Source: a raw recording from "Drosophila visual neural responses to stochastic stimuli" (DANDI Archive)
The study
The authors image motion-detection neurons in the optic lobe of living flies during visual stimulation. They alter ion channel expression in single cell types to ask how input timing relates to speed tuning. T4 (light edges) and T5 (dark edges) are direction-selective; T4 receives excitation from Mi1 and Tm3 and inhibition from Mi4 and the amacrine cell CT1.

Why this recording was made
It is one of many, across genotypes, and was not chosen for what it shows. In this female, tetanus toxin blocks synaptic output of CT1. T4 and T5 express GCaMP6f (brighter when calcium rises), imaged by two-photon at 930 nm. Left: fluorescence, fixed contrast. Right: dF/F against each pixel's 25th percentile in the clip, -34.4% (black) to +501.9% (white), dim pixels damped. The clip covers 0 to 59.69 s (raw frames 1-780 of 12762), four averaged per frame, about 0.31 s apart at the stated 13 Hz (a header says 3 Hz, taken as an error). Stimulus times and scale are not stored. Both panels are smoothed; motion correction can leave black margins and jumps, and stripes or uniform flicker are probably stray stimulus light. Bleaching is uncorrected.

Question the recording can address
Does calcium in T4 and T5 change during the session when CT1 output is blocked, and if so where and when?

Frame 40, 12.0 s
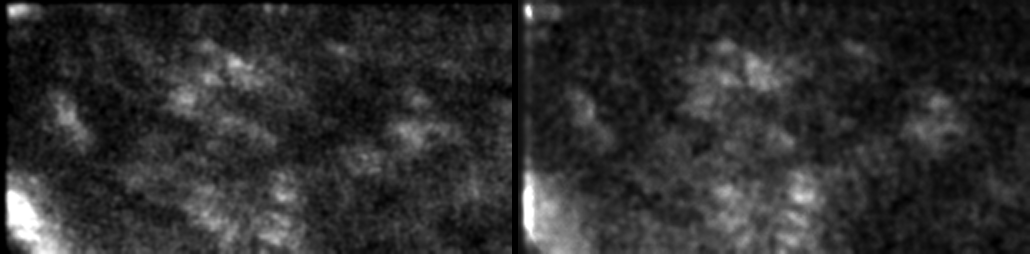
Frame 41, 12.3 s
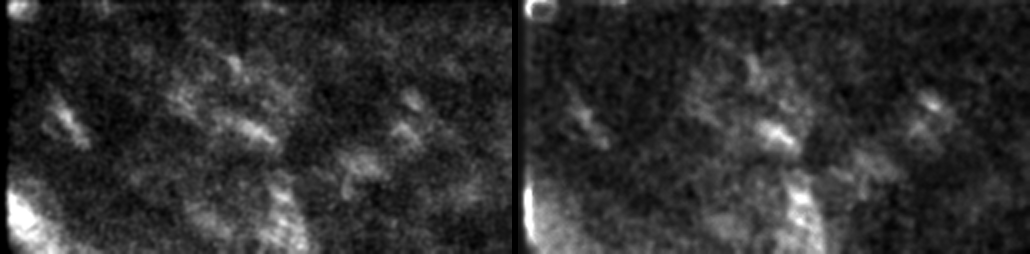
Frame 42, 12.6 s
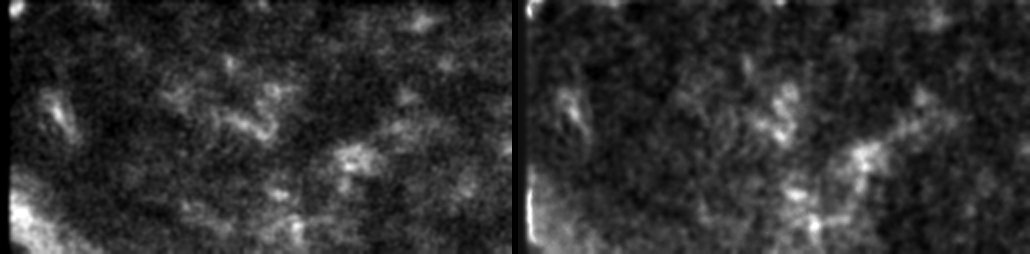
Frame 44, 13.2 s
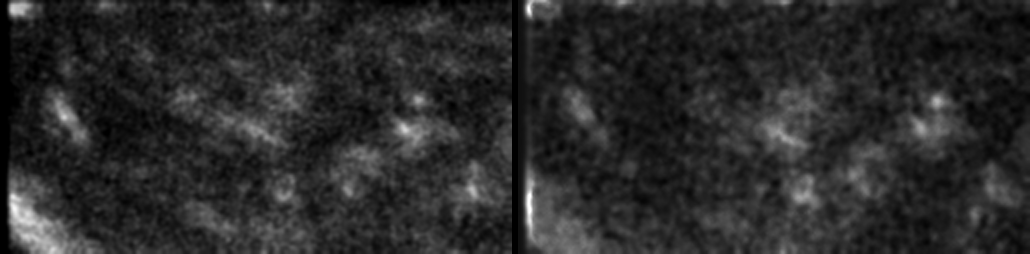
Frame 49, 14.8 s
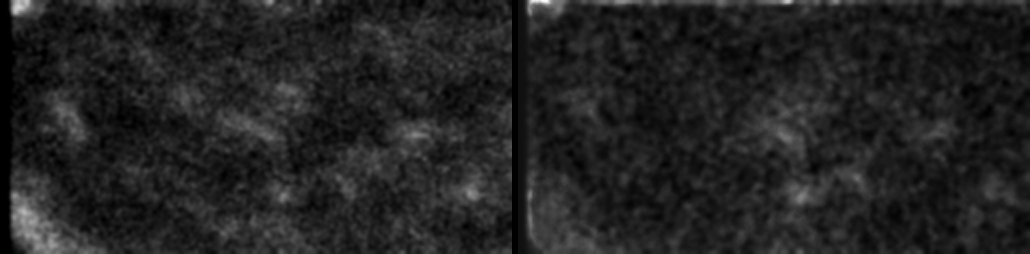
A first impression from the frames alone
The same T4/T5 arbors respond strongly to both travel directions. Seen: the middle process peaks at 12.3 s, when the front moves from the corner side to the far side. It peaks again at about 240% dF/F at 34.8 s, when the front moves the opposite way. The branched far-side cluster is also strong at 12.6 and 33.5-33.8 s, in nearly the same place and shape. Known: single T4/T5 cells prefer one direction, and each of the four subtypes projects to its own lobula plate layer. Inference: either these structures are dendritic neuropil where opposite subtypes overlap, or direction selectivity is weak here, as loss of CT1 inhibition could cause. The control flies were compared for front timing and not for bidirectional responses of the same arbor, so CT1 dependence is open.

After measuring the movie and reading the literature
Some fly motion-detector tissue answers both motion directions
Two patches of motion-detector tissue, in a fly with one inhibitory cell silenced, lit up strongly as activity swept across the tissue in opposite directions, most simply because differently tuned cells overlap there, though a loss of direction tuning could not be ruled out.

Missing first: nothing here labels single cells, the neuropil or the stimulus, and the planes are not matched between genotypes. The cause is therefore untested.

What is seen is real. In one clip, the middle process and branched cluster respond to two activity sweeps that cross the tissue in opposite orders (six ROIs, rank correlation -0.985). In the middle process 24 of 24 tiles answer both sweeps and 23 of 24 are nearly balanced. In the branch 50 of 63 answer both, but only 26 are balanced and 11 are clearly biased. The fine pattern repeats well in the middle (r = 0.75) and less well in the branch (0.43).

A second CT1-TNT recording shows the same anatomy and is probably the same fly. There the branch stays two-directional (72 of 78 tiles answer both, 44 balanced), but the middle is mostly biased (4 of 24 balanced). The title claim is thus narrow: some tissue in probably one fly.

Are controls different? My first, coarse measure said no. At finer scale they are: median index 0.20 and 0.30 in the CT1 recordings against 0.37-0.43 in two controls, and two-direction pixels 44-46% and 28-29% against 8-18%. This goes against my first reading and raises the chance that CT1 block matters. It does not establish it. The controls show adjacent bands of opposite preference (about -0.5 and +0.5), as lobula plate layers would, so tissue type is confounded with genotype, with one probable fly against two. Biased tissue also remains in the CT1 recordings (17% and 33-35% of pixels).

Overlap remains the better account. Stray screen light in the controls steps up by 54-59% after each sweep, so both sweeps are light edges. Two-direction pixels in the CT1 recordings barely answer the dark edges (ratio 0.17-0.22 against 0.35-0.42 in controls). Light-only responses fit T4 dendrites, which overlap densely across subtypes (PMC12724164); this step is inference. CT1 contacts all subtypes about equally and is proposed to suppress null responses, so the rival is plausible.

Could processing have produced it? Averaging four frames (0.31 s) blurs timing but cannot create two peaks 22 s apart. Spatial smoothing and the optical plane can merge neighbouring cells, which is the favoured explanation; finer software smoothing does not separate them in the main clip. The excerpt holds one sweep pair, so repeat reliability is untested within the clip. The source paper was not readable.

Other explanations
1. CT1 block weakens direction selectivity: about 25%. For: with 1-2 px smoothing the median |index| is 0.20 (main) and 0.30-0.31 (rec_15982413) against 0.38-0.43 and 0.37-0.40 in the two controls; two-direction pixels are 44-46% and 28-29% against 8-14% and 16-18%. The equality in my first, coarser measure (0.22, 0.28 against 0.23, 0.27) does not survive: smoothing and stray light in the controls had hidden the gap. CT1 contacts T4 and T5 dendrites and is proposed to suppress null responses. Against: effectively 1 CT1 fly against 2 control flies, and controls show banded, lobula-plate-like tissue, so genotype is confounded with tissue. Biased tissue persists in the CT1 clips: 17% and 33-35% of selected pixels exceed |0.4|, including neighbouring patches at +0.49 and -0.27.
2. A motion axis oblique to the preferred axes, or a local non-directional response to light increments: about 11%. Staggered local peaks exclude a full-field flash only. Not testable without logs.
3. Artefact: about 2%.

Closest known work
Nearest opened: PMC12724164 (in part). EM shows T4/T5 dendrites of four subtypes in a densely overlapping environment; same explanation, but anatomy only and no CT1 block. Left as new: at most one calcium example in one probable CT1-TNT fly.
PMC6338461 (in part): CT1 contacts T4 in M10 and T5 in Lo1, about equally for subtypes a-d; connectivity only.
PMC13211874 (in part): C2/C3 block alters T4/T5 null responses; different cells, axon ROIs sorted by direction and polarity.
PMC7069908 (in part): review of subtypes and layers.
PMC8371135 (in part): CT1 as an ON input to T5; no matching result in the passages read.
PMC5582866 (abstract only): enhancement and null suppression in all subtypes of intact flies.

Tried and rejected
My first claim that the index is equal across genotypes: rejected, since it held only with coarse smoothing (a check against). Index against smoothing: it falls with smoothing in control rec_15982757 (0.43 to 0.18 from 1 to 8 px) and only slightly in the main clip (0.20 to 0.16), so averaging creates two-direction pixels in that control, but the main clip's are already there at the finest scale available. Thresholded overlap of light and dark responses: at chance (0.80 against 0.83), uninformative. Agreement of light and dark direction preferences, 0.60 in rec_15982815 against 0.35 and 0.28 in the CT1 clips, is only 0.30 in control rec_15982757, so it does not separate genotypes. Sweep-map correlation is likewise not general: 0.12 in rec_15982757 and 0.42 in rec_15982815. Counting rec_15982413 as a second fly: rejected.

